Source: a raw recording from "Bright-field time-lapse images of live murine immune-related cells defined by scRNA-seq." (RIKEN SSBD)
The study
The depositors filmed single live mouse cells in bright field, then isolated each with an automated cell picker and assigned its type by single-cell RNA sequencing. One set covers three cell lines (T cell, leukemia, hematopoietic progenitor); the other covers primary blood CD4+ T, CD8+ T and B cells.

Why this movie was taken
It is one of many recordings in a collection linking the bright-field appearance of single cells to a sequencing-defined type; it was not chosen for a particular event. This cell was assigned to the hematopoietic progenitor line; the three lines were imaged as a mixture (inferred from the file name). Single greyscale panel, transmitted light, Nikon Ti2-E inverted microscope, 20x objective, one focal plane. There is no reporter: brightness is optical contrast and depends on focus. 30 frames, 1 min apart, 0 to 29 min. The field is 32 x 32 µm, enlarged 4x (bicubic) to 0.08 µm per pixel, with fixed contrast and no frames dropped or averaged. The crop appears re-centred on the cell in each frame (inferred), so travel across the dish cannot be read. No treatment, stimulus or control is recorded; medium, temperature and substrate are unknown.

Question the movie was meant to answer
What do the outline, size and internal texture of a cell of this type look like in bright field, and do they change over 29 min?

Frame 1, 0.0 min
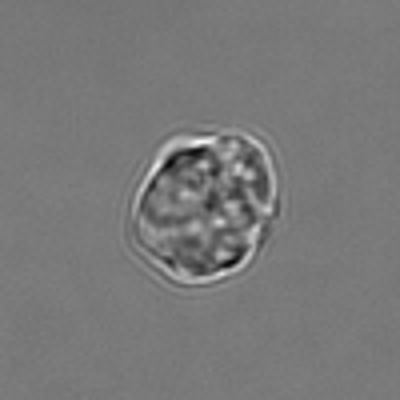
This is a single mouse cell from a hematopoietic progenitor line, a proliferating, undifferentiated blood-cell type that grows loosely attached or in suspension. In such cells a large nucleus usually fills much of the volume, ringed by cytoplasm with mitochondria, vesicles and granules. Beneath the membrane, an actin-myosin cortex sets the shape: its tension rounds the cell, while local actin assembly or cortical weakening lets the surface push out as ruffles, lobes or blebs. With no label, contrast comes from refractive-index differences, so organelles cannot be named with certainty. The recording asks how stable the outline, size and texture are over 29 min without a recorded stimulus.

The cell now looks intact, about 11 by 12.5 µm with a margin that is sharp except where a lobe joins it, so its cortex is not holding it as a simple sphere. The margin is gently angular, and a cleft on one flank sets off the rounded lobe, which could be a protrusion, a membrane fold or a bleb; one frame cannot decide. Small refractile bodies, probably vesicles or granules, crowd the side nearest the lobe, while the opposite side is smoother and may hold the nucleus. This asymmetry hints at polarity, but whether the cell is moving cannot be judged.

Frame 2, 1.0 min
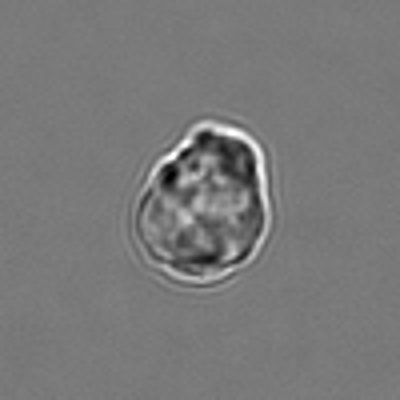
The cell has remodelled its surface within a minute, so the cortex is active rather than holding a fixed shape. The cleft has gone, and the cell is now pear-shaped, about 13 by 10.5 µm, with a blunt narrow end and a slight indentation on one shoulder. The narrow end lies within about 40° of the earlier lobe, so it may be the same protrusion drawn into the main outline. At the broad end, a shallow cap about 6 µm wide bulges beyond a dark inner line. This looks like a bleb, in which pressure pushes membrane away from a weakened or detached cortex, with the inner line possibly marking the old cortex. Blebs in other cells expand within about 10–30 s (PMC4632591), so one could appear between these two frames. A thin actin-filled fold seen edge-on could look similar.

Uneven actomyosin contraction probably narrows one end and drives cytoplasm toward weaker spots. The granular texture has also been rearranged beyond recognition, so the cell may partly have rolled or shifted in focus, carrying the cleft out of view. The polarity suggested earlier therefore remains open.

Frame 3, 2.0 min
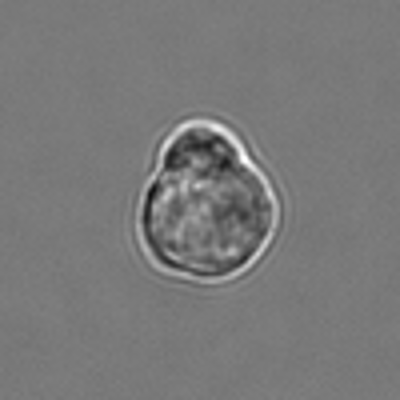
The cell has kept its narrow end for a second minute and sharpened it into a distinct lobe, about 7 µm wide and 4 µm long, joined to a rounded body about 11 µm across by a shallow waist. A band of stronger actomyosin contraction at the waist could make this shape, with pressure keeping the lobe's tip rounded. The darkest granular material now sits mostly in the lobe, while the body has a finer, more even texture. Probably the large nucleus fills the body and leaves organelle-rich cytoplasm in the lobe, as in the uropod, or rear knob, of polarized blood cells, but front and rear cannot be assigned without travel.

At the opposite end, the shallow cap has flattened into a nearly smooth outline, although a thin line still runs just inside the margin near where it stood. This fits a bleb whose cortex has re-formed and is pulling it back, a step that takes about 1–2 min in other cells (PMC4632591), although a fold flattening or rolling out of view remains possible. The persisting narrow end makes a lasting axis more plausible than it seemed at 1 min.

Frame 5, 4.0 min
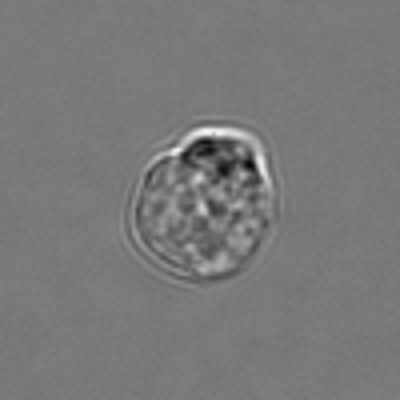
The cell has let its constriction relax and then partly re-formed it, so the lobe is a dynamic shape rather than a fixed knob. By 3 min the waist had nearly opened and the lobe had sunk into a low, blunt cone with a small notch near its tip. By 4 min it bulges again, about 6.5 µm wide but only about 2 µm high, with a sharp cleft on one side and an almost continuous flank on the other. Uneven actomyosin tension, stronger on the cleft side, could produce this. The lobe tilting or rolling remains an alternative, because its edge is now much crisper than the body's, suggesting they lie at different heights.

The darkest granules, probably organelle-rich cytoplasm, have stayed at this end throughout, so the internal axis has outlasted the changing outline. This strengthens the case for polarity, though not for migration. The body looks more coarsely mottled, which may only be focus, so the nucleus cannot be confirmed there.

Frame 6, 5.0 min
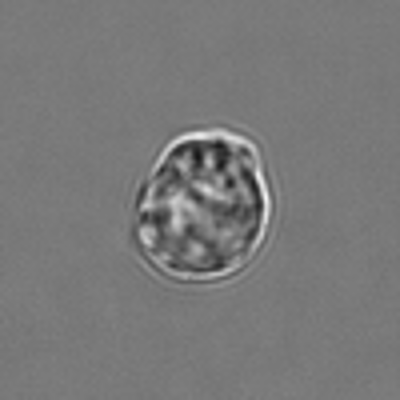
The cell has taken the lobe back into its main outline: the cleft is gone, and the narrow end is now a broad, flattened dome that slopes almost straight into the body. Probably the local contraction at the cleft relaxed, letting pressure even out and the cortex pull the contour smooth. Some unevenness in the cortex remains, with a slight dent on the opposite flank and a low bump on the dome. The cell measures about 10.5 by 12.4 µm, still clearly elongated and little changed in overall extent, so this looks like a redistribution of shape rather than a clear volume change.

Dark bodies still gather beneath the dome, but others now line the flank and the far end. Organelles may have spread as the lobe opened, or the cell may have rolled or settled, since its edge is now crisp around most of the body and the whole texture is coarser. The internal axis is therefore less secure than I suggested at 4 min.

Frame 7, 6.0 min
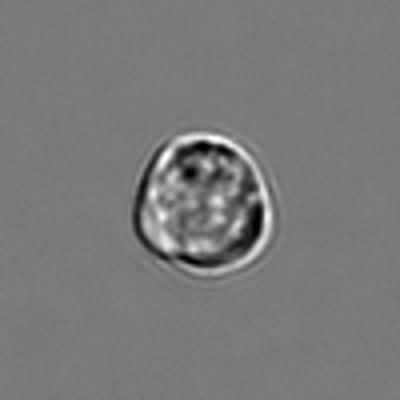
The cell has evened out its outline further. The dome is now a smooth curve, the low bump and flank dent have gone, and the long axis has shortened from about 12.4 to 11.5 µm while the width has risen slightly to about 11 µm. A cortex whose tension is becoming more uniform would round the cell this way, with little sign of volume change. It is not yet a sphere: it stays slightly narrower at the old lobe end, and a tiny kink interrupts the edge at the broad end.

Between that kink and the dome, one whole flank has reversed its edge contrast. Edge contrast depends on height relative to focus and on how evenly the light falls, so the cell may have shifted or tilted slightly, or that flank may have lifted or spread; the reversal alone does not show which. Dark crescents now line the dome and the opposite side around a finer-textured interior. They could be a cytoplasmic rim around a large nucleus, but the same optical change could produce them. One dark granule stands out near the dome, too little to restore confidence in a fixed axis.

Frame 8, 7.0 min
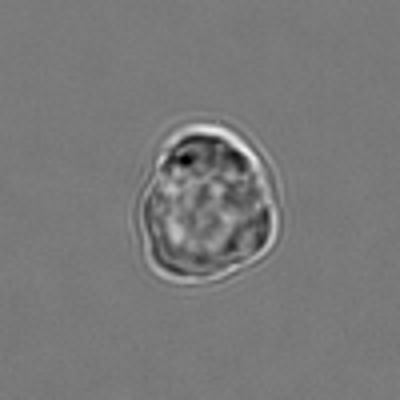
The cell has broken its rounding and elongated again, to about 12.4 by 10.7 µm, so the near-even cortex at 6 min was a pause rather than a resting state. The old lobe end bulges out as a dome about 8 µm wide, set off by a shallow notch on one flank and a nearly straight slope on the other. Renewed contraction at the notch could squeeze cytoplasm toward this end.

At the broad end, near the former kink, the margin now swells into a low bulge with an inner line running parallel to it, beside a slightly concave stretch. This resembles the cap at 1 min and may be another bleb or a fold.

Dark material again lies in the dome, including a granule that is probably the one seen at 6 min, which makes a recurring axis more likely than I allowed then. The reversed flank edge has returned to normal, favouring a brief tilt or height change over lasting spreading; this also limits how far the paler, finer texture can be read as reorganisation.

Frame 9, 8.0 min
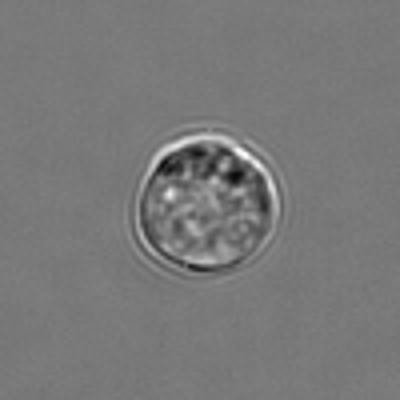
The cell has rounded up again within a minute, to about 11.3 by 11 µm, the closest to a circle so far. The notch has opened, the dome has sunk into the main curve, and the broad-end bulge with its inner line has gone. Probably contraction at the notch relaxed while the cortex re-formed under the bulge, letting tension even out. So quick a loss fits a retracting bleb, but a fold flattening or turning out of view would look alike. With near-round shapes at 6 and 8 min and elongation between, cortical tension seems to fluctuate, though this is too few cycles to call a rhythm.

Dark bodies still form a cap beneath the former dome, over a paler, finer interior, so the internal asymmetry does not depend on the lobe. The single granule can no longer be followed with confidence. Part of the broad end now has reversed edge contrast, so slight tilting may contribute to the rounding.

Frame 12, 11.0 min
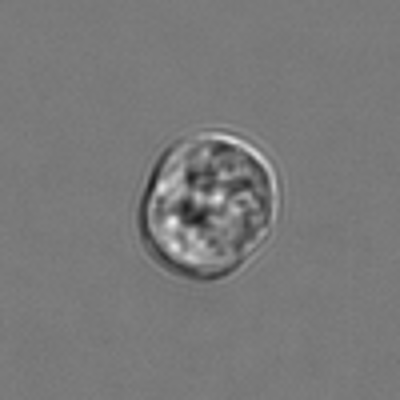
The cell goes on deforming gently, without forming a new lobe or clear bleb. By 9 min it skews into an oblique oval, with one shoulder of the former dome full and the other flattened. It then stands more upright at 10 min, and now measures about 11.8 by 10.4 µm, with two nearly straight flanks. Modest imbalances in cortical tension could do this. Its profile is about 10% smaller in area than in the first two minutes, but one plane cannot tell a loss of volume from a cell that stands taller.

The interior changes more. The dark cap gathers beneath the full shoulder at 9 min, thins at 10 min with a remnant near the opposite shoulder, and has largely gone now, while the darkest clump lies near the middle. Organelles may have moved inward, or the cell may have turned. The edge cannot decide: the reversed contrast seen at the broad end at 8 min has since spread along the adjoining flank, and it stays opposite the brightest edge much as at 6 min, as uneven light on a slightly defocused cell could produce. Such light could also shade the former dome, so the dark cap is weaker evidence for the recurring axis I favoured at 7 and 8 min, although an axis that turns with the cell remains possible.

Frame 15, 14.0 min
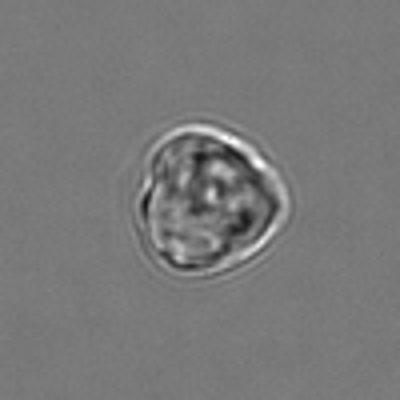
The cell ends its quiet spell by bulging locally, then reshaping its whole outline. At 12 min it is still a smooth oval, about 11.5 by 10.3 µm. By 13 min a pale bump about 3 µm wide, with little granular content, protrudes on one flank below a sharp cleft. This fits a young bleb, in which membrane and fluid push out ahead of the organelles, though a small actin-filled fold is possible. By 14 min the bump is no longer separate and the cell is a rounded triangle about 12 µm across, tapering to a blunt corner on the same side. Cytoplasm may have flowed into the weakened region while cortical tension straightened the adjoining flanks, but rolling could also replace one profile with the other.

The opposite flank is now notched, with a thin cap beside it, so the cortex is uneven in two places. A dark clump lies near the tapered corner, probably organelles, recalling the early lobe. Because the texture and edge contrast also changed, this only modestly revives the idea of a recurring axis.

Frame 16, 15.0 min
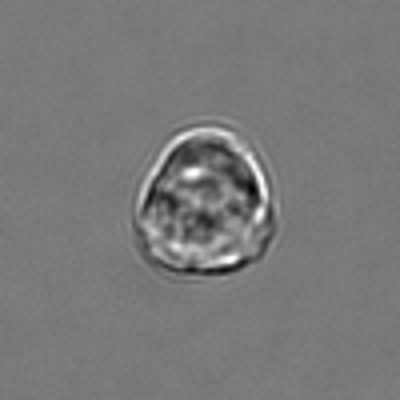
The cell has redrawn its outline again: the blunt corner has been pulled in, and the triangle has become a bell, about 11.7 by 11.2 µm, with a narrow dome at one end and a broad, flattened base. The similar overall size points to cytoplasm being redistributed, probably by cortical tension drawing in the dome's flanks while the base spreads. The notch and thin cap on the opposite flank have also gone.

Where the former corner was, a low, pale bulge about 4 µm long now lies outside a bright inner line. Like the bump at 13 min, it contains little granular material and could be a bleb or a fold. Their appearance on the same side hints at a lasting weak spot.

The bell is not simply the triangle turned, because the darkest material now lies beside the bulge rather than in the narrow end. The edge contrast reverses between dome and base, but the dome carries the brightest edge on much the same side as in most earlier frames. Uneven light with a small height change could therefore explain much of the new texture without any tilt. This weakens the recurring axis that I cautiously revived at 14 min.

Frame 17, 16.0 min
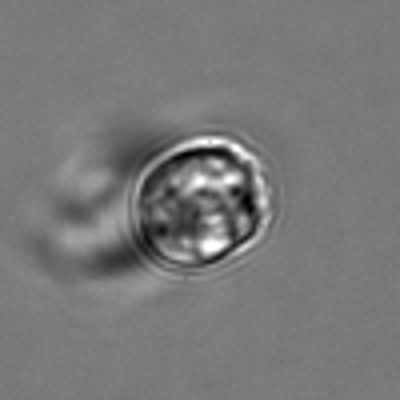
The cell has pulled its bell back into a compact, nearly round outline, about 10.9 by 10.7 µm. The narrow dome and flattened base have gone, and the pale bulge is no longer distinct, leaving at most a thin, pale, scalloped rim outside the dark material. This fits a bleb being drawn back as its cortex re-forms, or a fold turning partly out of view. More even cortical tension probably drew the cell in. The smaller profile may mean it now stands taller, so it need not have lost volume. Tension is still uneven: one flank is straight and meets the scalloped margin at a blunt corner.

The darkest clump still lies under that margin, close to its 15 min position beside the bulge, so not all the organelles have been reshuffled. Elsewhere the texture is coarser and brighter, and the edge contrast is more uniform, so a height change probably contributes.

A large, blurred body now lies beside the cell, probably a neighbouring cell at another height; light passing through it may also alter the texture. The intact boundary argues against an outgrowth, but contact cannot be judged, nor which of the two moved.

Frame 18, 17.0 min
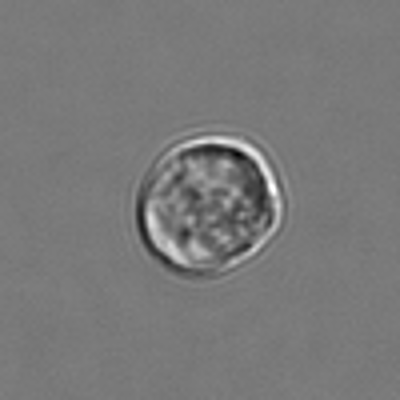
The cell has kept its compact, nearly round form while smoothing its remaining rough edge, so cortical tension is probably becoming more even. The scalloped margin is now a smooth curve, but the straight flank and blunt corner beside it persist for a second minute, marking one stretch of cortex that has not relaxed. The outline has widened only slightly, to about 11.4 by 11 µm, which a small change in height or focus could explain without any gain in volume.

The dark clump under the old scallops has faded, and the whole interior is finer and paler. The flank that faced the blurred body has reversed edge contrast, as that side of the cell also did at 6 and 9–13 min, so uneven light and a small height change are enough to explain it and tilting need not be invoked. The coarse texture at 16 min was therefore more likely optical than an organelle rearrangement.

The blurred body itself has gone, leaving no visible tether, which fits a neighbour passing briefly at another height. Either cell could have moved, and whether they touched remains unknown.

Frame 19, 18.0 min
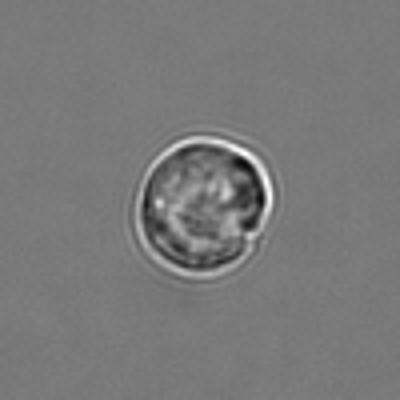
The cell has stopped smoothing itself and folded its cortex inward at one point, cutting a sharp cleft into the flank that had stayed straight for two minutes. That stretch was therefore probably under persistent tension, and a stronger local actomyosin contraction could have buckled or pinched it. A fold rolling into profile remains possible. The rest of the outline is rounded, and the overall size is nearly unchanged at about 11.5 by 10.9 µm, which points to local reshaping rather than volume change.

On one side of the cleft, the cell now bulges as a low, broad lobe packed with the darkest material, probably organelle-rich cytoplasm. The lobe is not an organelle-poor bleb like the candidate at 13 min; it resembles the cleft-and-lobe shape at 0 and 4 min, so the recurring axis regains some support. The reversed edge contrast has gone, so a tilt or height change probably also sharpened the dark lobe and the thin dark rim around a paler interior, leaving the nucleus unconfirmed.

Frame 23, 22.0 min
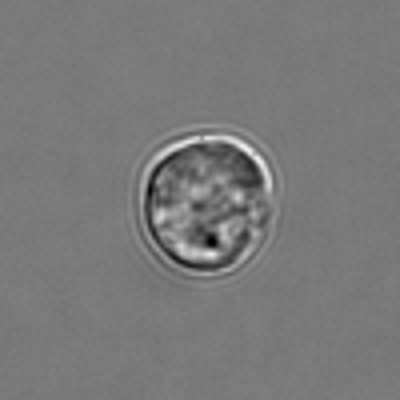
The cell largely undid its fold within a minute and then cycled through one more angular shape before rounding up, so the 18 min cleft was a transient buckle rather than the start of a lasting lobe. By 19 min the flank has opened to no more than a shallow step, and the cell is a taller oval with a new shallow dent near one end. At 20 min it has a blunt dome between straightened flanks, which probably reflects uneven cortical tension. By 21 min it has drawn in to about 11 by 10.5 µm, and it keeps that size now, with no clear sign of lasting volume change.

One flank remains irregular: the crisp edge breaks up over about 3.5 µm beside a low, grainy patch, which may be a small fold, a bleb or membrane out of focus.

The dark lobe cytoplasm did not stay together. Separate clumps appear at 19 and 20 min, fade, and leave one compact dark body near the margin. Rolling or refocusing could explain this, so the recurring axis loses the support I gave it at 18 min.

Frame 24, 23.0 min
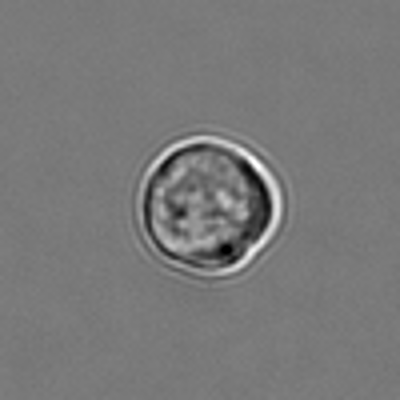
The cell has re-formed a crisp, continuous margin along its irregular flank and pushed it out as a broad, blunt bulge, bounded on one side by a shallow dent and on the other by a nearly straight stretch. The grainy patch was therefore transient: a bleb whose cortex re-formed, a small fold that smoothed out, or membrane that rolled back into focus. Stronger cortical tension at the dent could drive cytoplasm into the bulge. The outline is about 11.2 by 11 µm, so lasting swelling is not evident.

Dark material now forms a crescent about 7 µm long under the bulge, beside a paler, mottled, roughly round region about 8 µm wide. This could be organelle-rich cytoplasm pressed against a large, off-centre nucleus, but the clearer edge suggests that tilt or focus contributes. One compact dark body, probably the same granule as at 22 min, lies about 1.5 µm closer to the dent, a modest shift that fits either cytoplasmic flow or slight rolling. The crescent alone does not restore a fixed axis.

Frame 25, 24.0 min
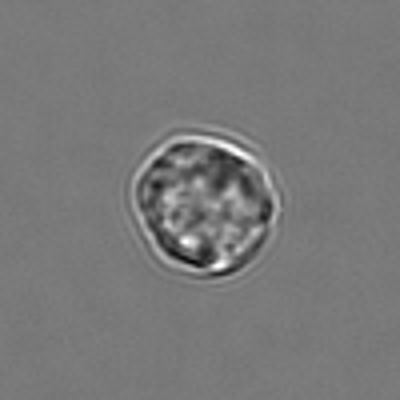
The cell has drawn in its broad bulge and filled out the dent beside it, trading one lopsided shape for a rounded polygon about 11.6 by 11 µm. Contraction at the dent probably relaxed while tension rose across the bulge, where the margin now meets a straightened flank at a blunt corner. With the overall size nearly unchanged, this looks like redistributed cytoplasm rather than swelling.

The dark crescent has broken into separate patches, and the paler, roughly round region has given way to coarse mottling, so the off-centre nucleus I suggested at 23 min loses support. Organelles may have dispersed as the bulge sank, but the former dent flank now has reversed edge contrast, so rolling or a height change could explain much of this. The compact granule can no longer be identified; two bright spots have appeared nearby, and one could be that same granule at a different height.

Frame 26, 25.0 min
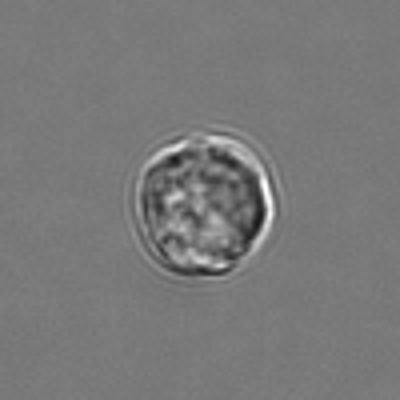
The cell has rounded off its polygon into a fuller outline, about 11.4 by 11 µm, while raising a thin, pale cap over one shoulder. The cap is about 5 µm long and 1 µm deep, lies outside the dark granular material, and contains almost no granules itself. This fits a shallow bleb, with membrane and fluid separated from the underlying cortex, but an actin-rich fold or a tilted edge could look similar. Beside it, the margin breaks at a small grey knob, and the next stretch is nearly straight, so cortical tension remains uneven. The similar overall size gives no sign of lasting swelling.

Dark material now lines the neighbouring flank, while the dark patch near the former bright spots has gone. The reversed-contrast edge has shifted back to the side where it usually lies, so it is weak evidence for rolling, which remains possible. The compact bright spots have given way to streaks just inside that edge, making my 24 min suggestion that one was the tracked granule less likely.

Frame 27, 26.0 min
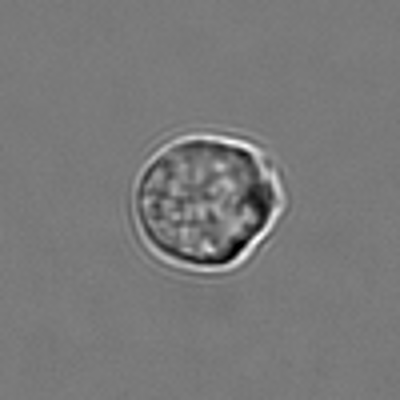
The cell has pulled one flank out to a blunt point, lengthening to about 11.7 by 10.7 µm, while the opposite side stays smoothly rounded. A nearly straight stretch about 5–6 µm long leads up to the point on one side, and a small notch with a grey knob interrupts the margin on the other. Uneven cortical tension, taut along the straight stretch and weaker at the point, could push cytoplasm there without a clear gain in volume.

The pale cap no longer covers its old shoulder, but a knob and a thin pale rim lie in the same order about 60° farther around the margin. The cell may therefore have turned, carrying the bleb or fold with it, rather than retracting it and making another.

Dark material, probably organelle-rich cytoplasm, now gathers behind the point and at the far end of the straight stretch. The edge contrast is now more uniform, so a height change probably contributes to the finer interior texture.

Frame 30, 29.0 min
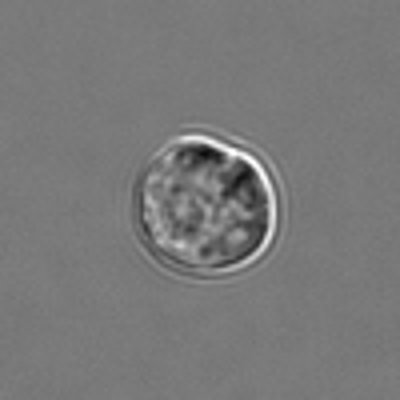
The cell keeps reshaping to the last frame, drawing in its point and then folding its cortex elsewhere. By 27 min the point is gone and the cell is an oblique oval, about 12 by 10.5 µm. By 28 min it is nearly round apart from a sharp cleft, probably a local actomyosin pinch or buckle, which then opens into a shallow dent as the cell measures about 11 by 11 µm. This again looks like redistributed cytoplasm, without clear volume change.

Dark material, probably organelle-rich cytoplasm, flanks the indentation on both sides at 28 and 29 min, while the indentation shifts about 30° around the margin. The cell may therefore have turned slightly, carrying both along. The opposite flank again has reversed edge contrast. Through nearly the whole recording the brightest edge faced one fixed direction while the outline kept changing, which points to uneven light rather than tilting and means that some of the darker cytoplasm beside that edge may be shading.

Over 29 min, the cell has stayed intact and similar in size, without dividing. Its outline changes minute by minute, but no lasting polarity is established, and the texture changes cannot be separated from rolling, focus or shading.

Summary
The cell's shape probably reflects a balance between internal pressure and an uneven actin-myosin cortex. Where the cortex tightens, the margin narrows or folds; where it weakens, cytoplasm or a bleb can bulge out. The cell was pear-shaped at 1 min, carried a distinct lobe at 2 min, lost and partly re-formed it by 4 min, and was nearly round at 6 and 8 min. After a quieter spell, it raised a pale bump at 13 min, became triangular at 14 min and bell-shaped at 15 min, then compact at 16–17 min. Sharp clefts appeared at 18 and 28 min and opened to a shallow step or dent within a minute. It was near-round again at 21–22 min, and ended with a shallow dent at 29 min.

Most changes reversed within one to three minutes, which fits a pliable, continually adjusting cortex. Force, actin and myosin were not measured, and rolling could mimic some events. The cell stayed intact and did not divide; migration cannot be judged.

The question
Partly answered. The outline ranges from nearly round (8, 22 min) to lobed (0, 2, 4 min), bell-shaped (15 min) or dented (29 min), and it clearly changes from minute to minute. The profile is usually about 10.5–12 µm across, up to about 13 µm long when lobed. Its area was about 10% smaller at 9–11 min than at the start, with no sustained growth or shrinkage; one plane cannot give volume.

The interior is granular and mottled, often with dark clumps near the margin (6, 22, 29 min) and no identifiable nucleus. Its texture changes too, but from one minute to the next it usually matches no better than between distant frames, so organelles cannot be followed. The brightest edge and the reversed edge opposite it kept nearly the same direction throughout, so uneven light with small height changes explains the reversals better than rolling. One cell cannot show what is typical of its type: of three other progenitor-line recordings, one deforms about as mildly, while two at times throw out much larger protrusions and at others are almost round.

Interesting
1. Pale, granule-poor caps or bumps appeared at 1, 7, 13, 15 and 25 min and were usually gone or altered a minute later. They may be blebs, meaning local cortex detachment and repair; moderate confidence. The timing fits: blebs elsewhere expand in about 10–30 s and retract over 1–2 min (PMC4632591). Filming membrane and F-actin reporters every few seconds would show whether membrane leads and actin follows; a fold should contain actin from the start.

2. Dark, granular material lay beside clefts or dents at 4, 18 and 28–29 min. Contraction could be coupled to an organelle-rich side, suggesting a hidden polarity; low confidence. The darker side of the cell faced roughly the same direction in 25 of 30 frames, usually toward the brightest edge, and most of the exceptions came when that edge asymmetry was weak. In another recording two overlapping cells share one such direction, so shading by uneven light is a strong alternative, although a stable organelle-rich side is not excluded. Three-dimensional imaging of labelled nucleus, mitochondria and myosin could test this, with myosin inhibition asking whether the clefts need contraction.

3. A cap and knob apparently moved about 60° around the margin from 25 to 26 min, and a dent with flanking dark material about 30° the other way from 28 to 29 min. The whole cell may be turning; low confidence, because the interior gives only a weak match to these rotations. Surface-bound beads, a nuclear label and uncropped z-stacks would separate rolling from travelling cortical deformation.

